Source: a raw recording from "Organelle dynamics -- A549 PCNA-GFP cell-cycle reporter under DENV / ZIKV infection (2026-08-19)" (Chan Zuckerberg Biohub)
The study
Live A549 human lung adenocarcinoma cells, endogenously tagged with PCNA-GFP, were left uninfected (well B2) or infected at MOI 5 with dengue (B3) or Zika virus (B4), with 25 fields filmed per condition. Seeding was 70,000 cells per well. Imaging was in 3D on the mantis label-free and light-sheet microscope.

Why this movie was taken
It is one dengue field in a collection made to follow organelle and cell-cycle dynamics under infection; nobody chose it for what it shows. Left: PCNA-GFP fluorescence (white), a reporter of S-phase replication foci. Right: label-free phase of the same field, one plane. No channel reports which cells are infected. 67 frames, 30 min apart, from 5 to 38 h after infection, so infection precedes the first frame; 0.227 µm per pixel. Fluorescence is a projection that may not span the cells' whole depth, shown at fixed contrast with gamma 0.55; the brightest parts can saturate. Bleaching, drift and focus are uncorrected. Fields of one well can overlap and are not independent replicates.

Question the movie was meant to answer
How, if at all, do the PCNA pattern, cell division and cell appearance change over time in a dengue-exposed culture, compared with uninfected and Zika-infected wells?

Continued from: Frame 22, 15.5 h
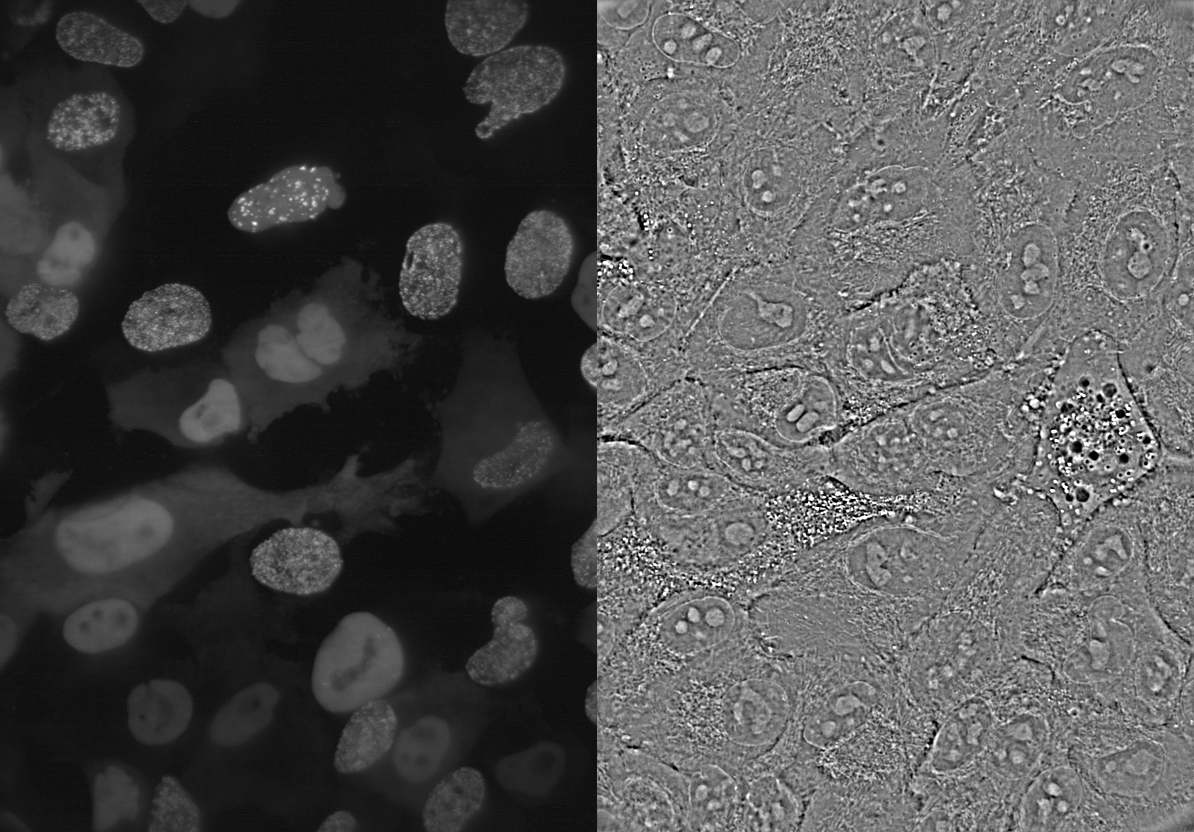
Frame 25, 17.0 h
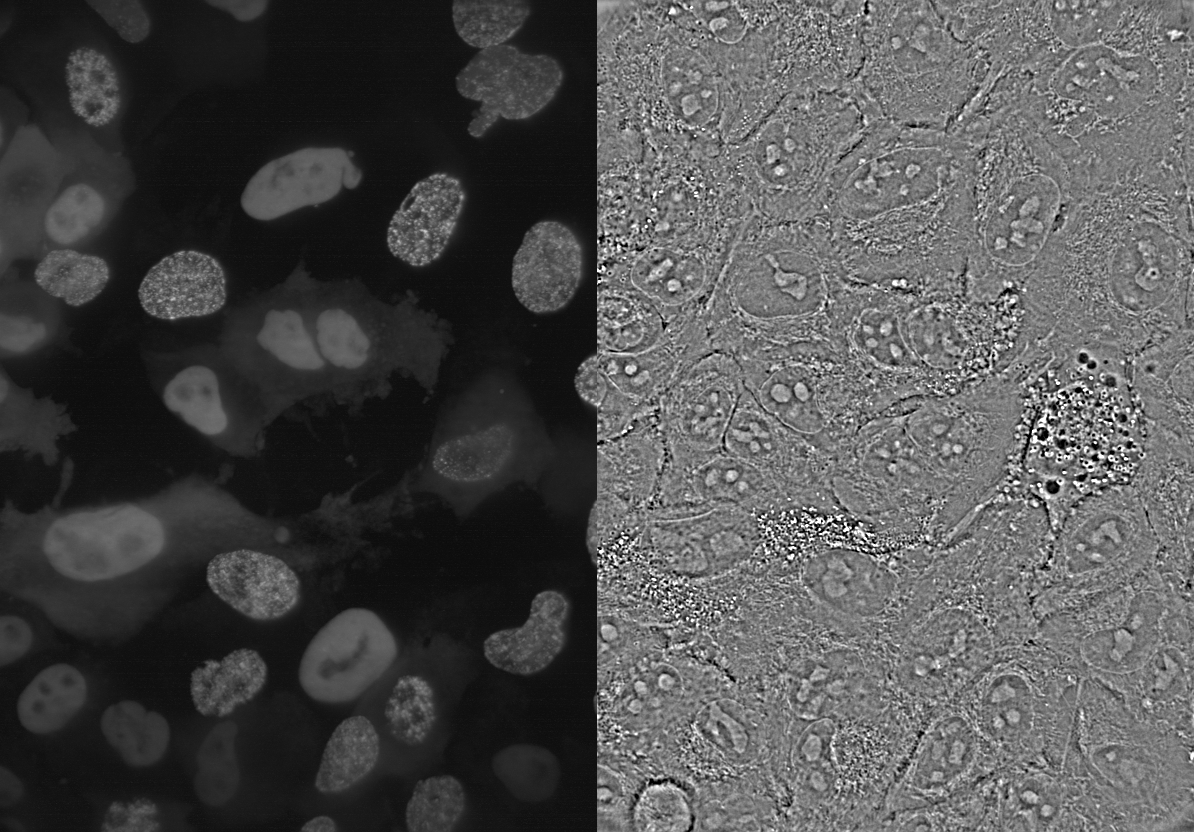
S phase still finishes on a normal-looking course in this dengue-exposed culture. The elongated nucleus near the top has large bright PCNA foci at 15.5 h, but by 16.0 h it is smooth except for nucleolar gaps, and it stays so. Its last late-replicating domains have probably finished and unloaded their clamps, putting it in G2. Its bleb remains smooth too. The large nucleus that finished earlier has stayed in apparent G2 for about 2.5 h without dividing, not long enough to suggest arrest.

Other cells start replication: a smooth nucleus near the lower edge has foci by 16.0 h, and a dim one beside the large G2 nucleus goes from nearly smooth at 16.5 h to coarse foci at 17.0 h.

A PCNA-low cell has rounded up at the lower edge, probably for mitosis, though phase shows no clear plate. The vacuolated cell fills with more vacuoles and its PCNA foci weaken; S-phase completion, stress or altered focus could explain this.

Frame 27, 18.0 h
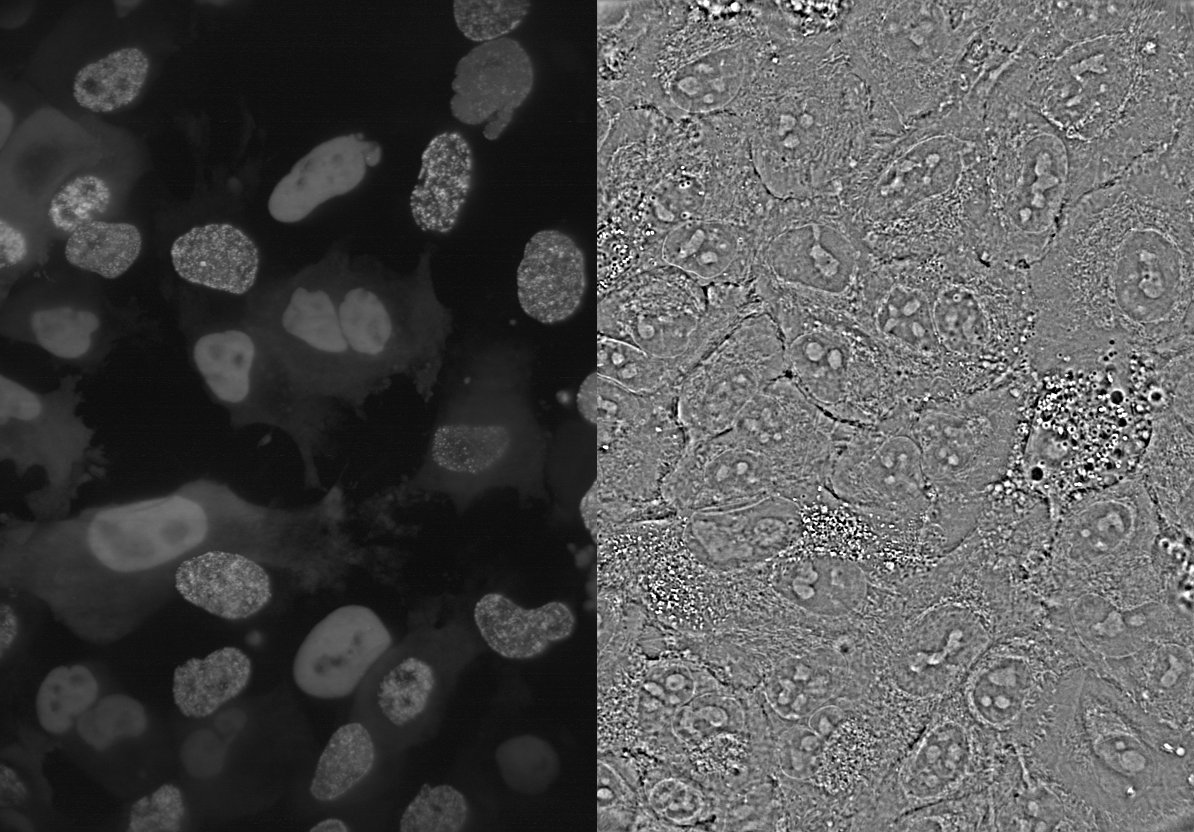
The first cells die in this dengue-exposed culture. At the upper edge, a cell with a smooth, bright PCNA nucleus at 17.0 h blebs violently by 17.5 h and is a granular ball at 18.0 h. At the right edge, another breaks up by 18.0 h, releasing rounded, PCNA-containing fragments. Apoptosis is likely, but no marker shows its trigger.

S-phase entry continues and is abrupt: a nucleus near the left edge is smooth with clear nucleolar gaps at 17.0 h, but by 17.5 h its PCNA forms bright, coarse foci that persist at 18.0 h. Free clamps have probably been loaded at newly fired origins within 30 min, leaving a dimmer diffuse pool. The oval nucleus in the upper right is already replicating and gathers its PCNA into larger clusters, suggesting progress toward late S.

The two apparent G2 nuclei stay smooth. The larger is now about 3.5 h past replication, somewhat longer than the 1.5-2.5 h that earlier nuclei here took from clearing their foci to mitosis, but too little to call arrest. The paired nuclei also remain smooth within one outline.

The rounded PCNA-low cell has flattened by 17.5 h and shows a nucleus, consistent with mitotic exit, though no second daughter is identifiable. The vacuolated cell's PCNA foci persist, so their earlier weakening did not mark S-phase completion.

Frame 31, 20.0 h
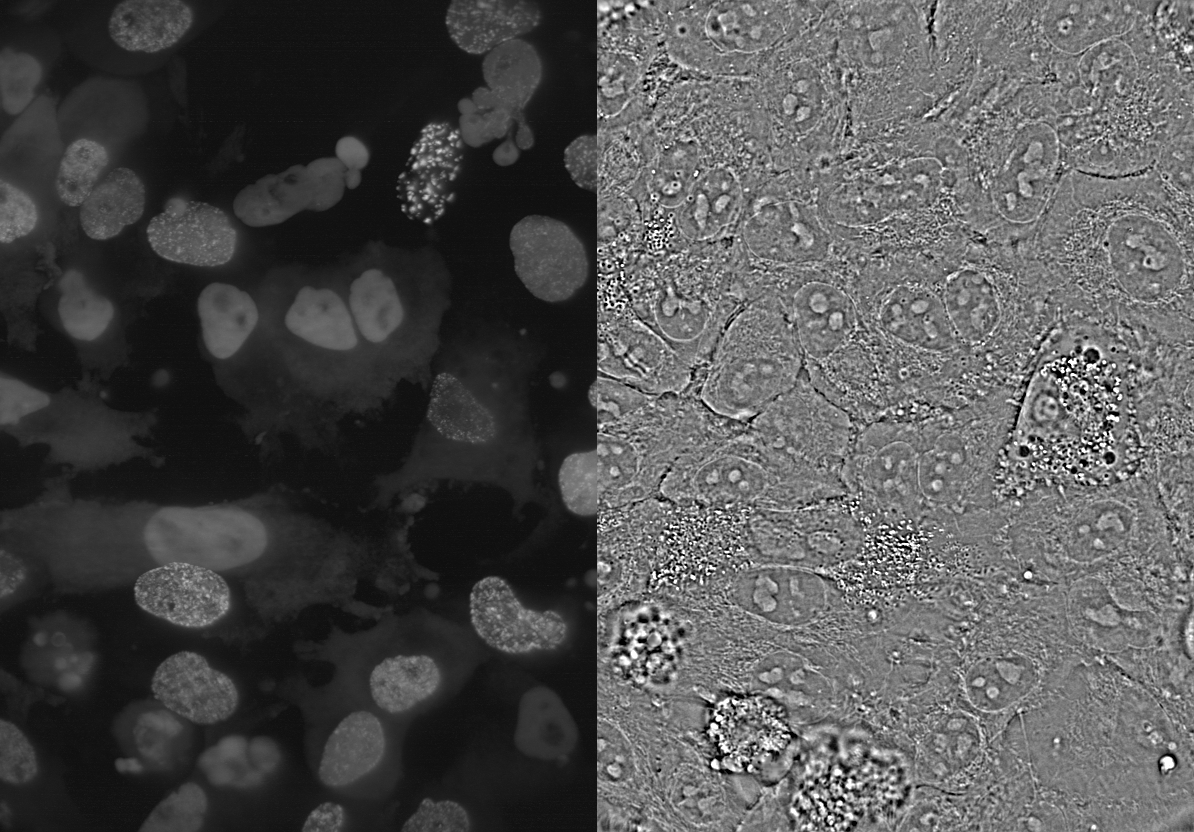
Cell death spreads in this dengue-exposed culture and now probably takes a cell from G2. Three neighbouring cells near the lower left contract one after another from about 19.0 h into granular, blebbed spheres. Their dim, smooth PCNA nuclei shrink or break into rounded lobes by 20.0 h, which fits apoptosis better than mitosis. The large G2 nucleus is intact at 19.5 h but gone by 20.0 h, when a large, violently blebbing cell joins this cluster carrying PCNA lobes too bright to come from the dim neighbours. It probably died without dividing after about 5.5 h in G2, over twice the 1.5-2.5 h that earlier cells here took to reach mitosis, so a G2 delay may have come first. Dengue, interferon signalling or general stress could be responsible, and infection is unmarked. The vacuolated cell stays attached and keeps its faint foci.

The other apparent G2 nucleus dims and wrinkles as its bleb swells into a bright sphere, and a dim lobed nucleus nearby sprouts several blebs; weakened nuclear envelopes are one possible cause. The oval upper nucleus reaches late S, its PCNA gathered into large, discrete clusters. Near the lower edge, however, a finely speckled nucleus turns smooth between 19.5 and 20.0 h without forming large late foci, so its replication may have stopped rather than finished.

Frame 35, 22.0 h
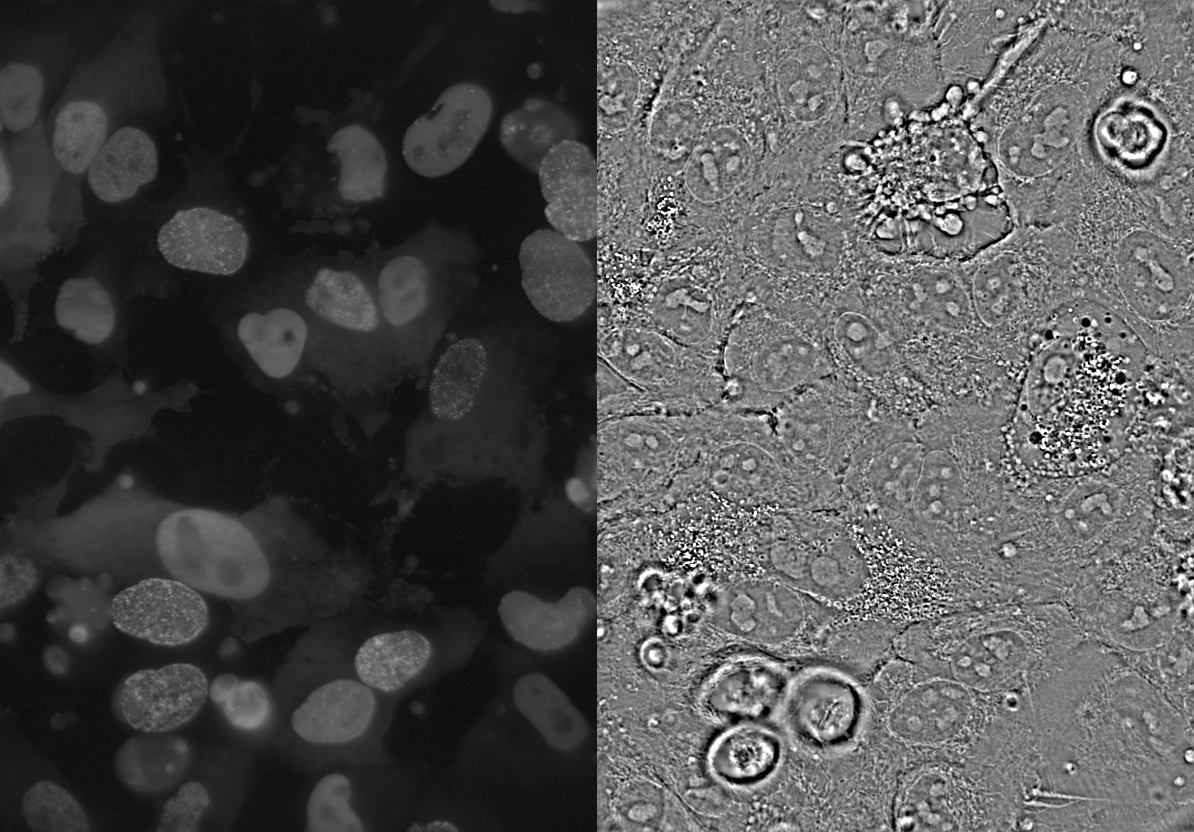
Cell death is spreading in this dengue-exposed culture, and nuclear blebbing now looks like an early sign of it. The dim lobed nucleus that had sprouted blebs breaks into fragments by 21.0 h as its cell becomes a granular ball, which condenses to a small sphere by 22.0 h. The wrinkled G2-like nucleus stays in a flat cell until 21.5 h, then shrinks as the cell retracts and blebs violently, so it probably died without dividing. In the lower-left cluster, three corpses are smooth, rounded remnants by 21.0 h, as in late apoptosis or secondary necrosis. Dengue remains only one possible cause.

Replication changes unevenly in survivors. The oval late-S nucleus loses most of its large foci by 20.5 h and is smooth by 22.0 h, so it probably reaches G2. The kidney-shaped nucleus loses its foci over the same hours without first gathering them into large clusters, while other nuclei keep theirs, so focus alone is unlikely; origin firing may have paused. One of the adjacent paired nuclei gains foci at 20.5 h while its partner stays largely smooth. Nuclei sharing cytoplasm usually enter S together, so this weakens the failed-cytokinesis reading.

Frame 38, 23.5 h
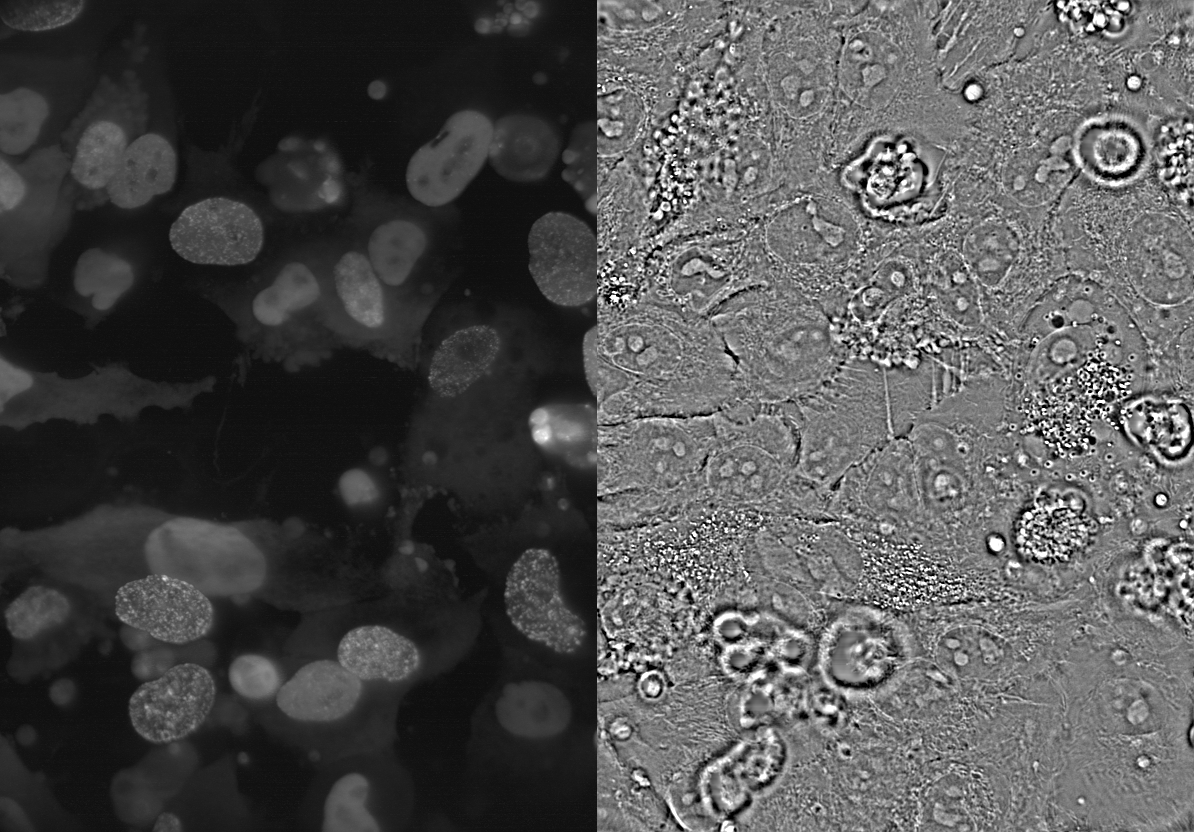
Cell death is now outpacing division: no new mitosis is clear, while several more cells contract. The wrinkled G2-like nucleus breaks into PCNA-containing lobes by 22.5 h, and its blebbing cell condenses to a compact body by 23.5 h, confirming death without division. Below the vacuolated cell, a flat, PCNA-low cell blebs at 22.5 h and is a granular ball by 23.0 h. A right-edge cell condenses with bright PCNA lobes, and one near the upper left blebs by 23.5 h. This speed fits apoptosis, but cannot identify dengue as the trigger. The smooth heart-shaped nucleus also shrinks as its cell retracts, so it may be next.

Replication resumes alongside. The kidney-shaped nucleus at lower right, smooth from about 21.0 to 22.5 h, regains foci at 23.0 h and has coarse ones by 23.5 h. It is the same nucleus that was replicating until 20.0 h and it has not divided, so this is a restart within one S phase, not G1 exit. The vacuolated cell survives with its foci, so vacuolation does not mean imminent death.

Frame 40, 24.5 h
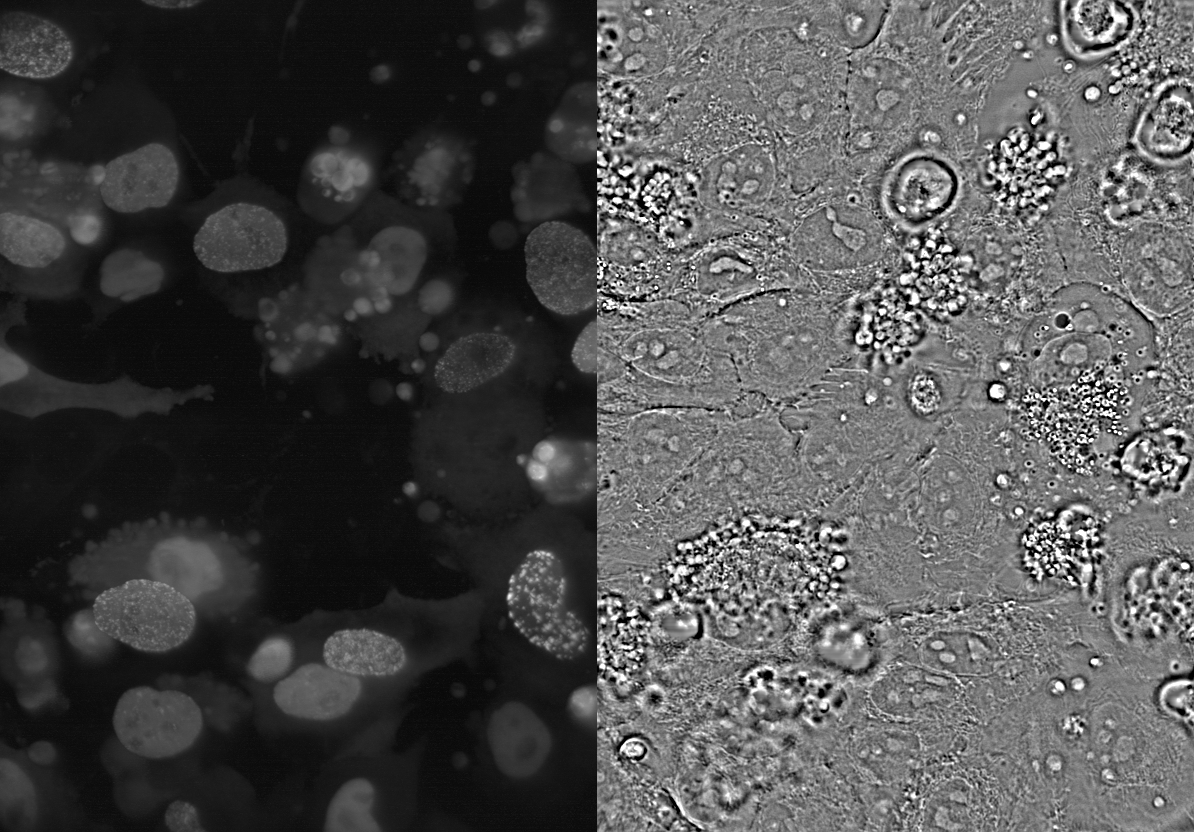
Cell death continues to spread, now from several cell-cycle states. The heart-shaped nucleus I flagged breaks into PCNA-containing lobes by 24.0 h. The oval nucleus beside it, which had carried replication foci since 20.5 h, follows by 24.5 h, while its smooth partner stays intact, so deaths cluster but are not simultaneous, and S phase gives no protection. The smooth nucleus at upper right, probably G2, is intact at 23.5 h, but by 24.0 h its cell is blebbing with dispersed PCNA, and it becomes a granular ball without dividing. Caspase-driven contraction would fit, but no marker tests that. Near the lower left, the large smooth nucleus shrinks as its cell retracts and blebs, probably starting the same course.

Replication still finishes in survivors: the lower of two lower-left nuclei loses its coarse foci over the hour, entering probable G2, while the upper one keeps fine foci. The kidney-shaped nucleus now gathers its PCNA into large, bright foci, the late-S pattern. Its foci first appeared at about 9.5 h, so this S phase has already lasted some 15 h, including its lull. In HeLa cells S phase averages about 7 h [PMC3447815]. The vacuolated cell persists.

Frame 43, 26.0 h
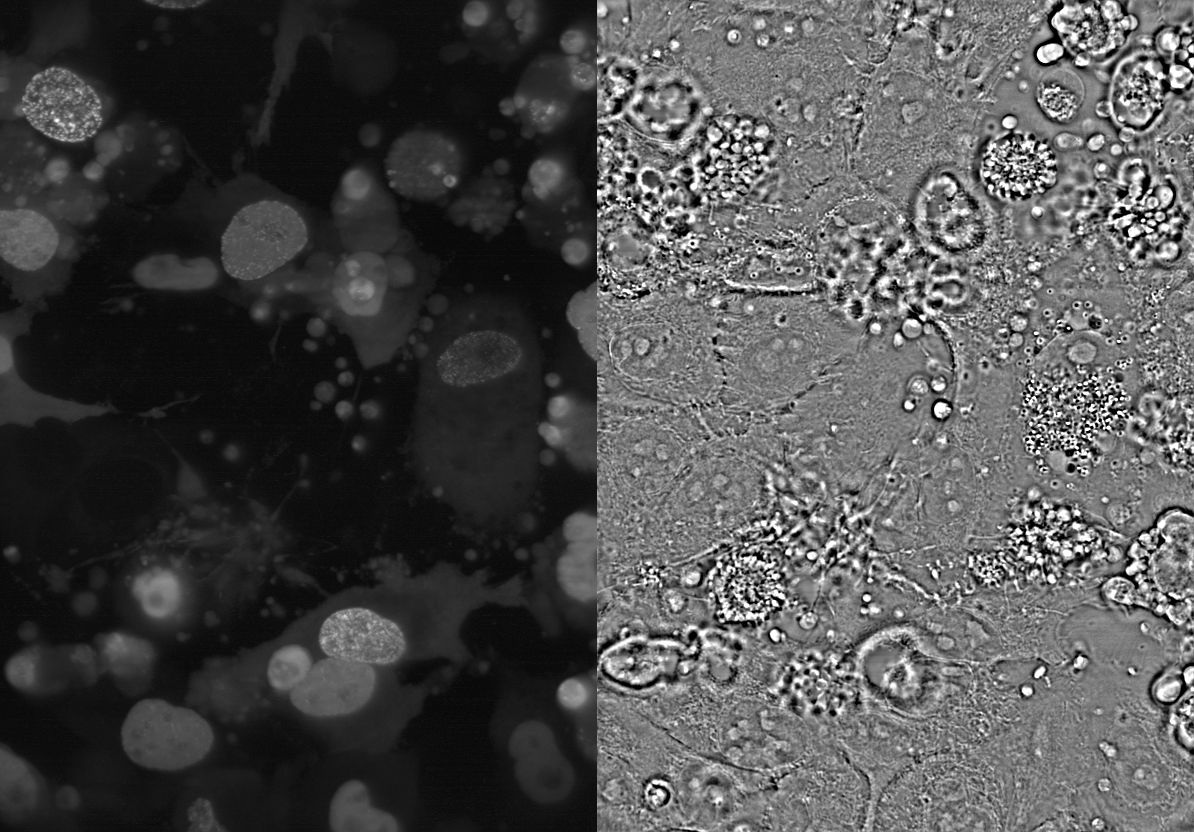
Cells keep dying both in S phase and from smooth-nucleus states, and death dominates this dengue-exposed culture. A finely speckled nucleus at upper left is intact at 25.0 h, but by 25.5 h it is shrunken and smooth in a violently blebbing cell, and only PCNA-containing fragments remain at 26.0 h. The upper of the two lower-left nuclei still has fine foci at 25.0 h, then condenses by 25.5 h in a granular ball, so it probably dies before completing replication; the smooth, probable G2 nucleus below it stays intact. The large retracting cell above them detaches, leaving fibrous remnants.

The kidney-shaped nucleus reduces its large foci to fewer spots at 25.0 h and is almost smooth at 25.5 h, as when late S finishes. Onset to clearance took about 16 h, including the lull around 21-22.5 h, so replication was slow but completed. By 26.0 h its cell has probably retracted to the right edge.

Survivors still replicate: the upper-left corner nucleus and one of the paired nuclei near the lower edge brighten coarser foci, while its partner stays smooth. The vacuolated cell persists, still with foci.

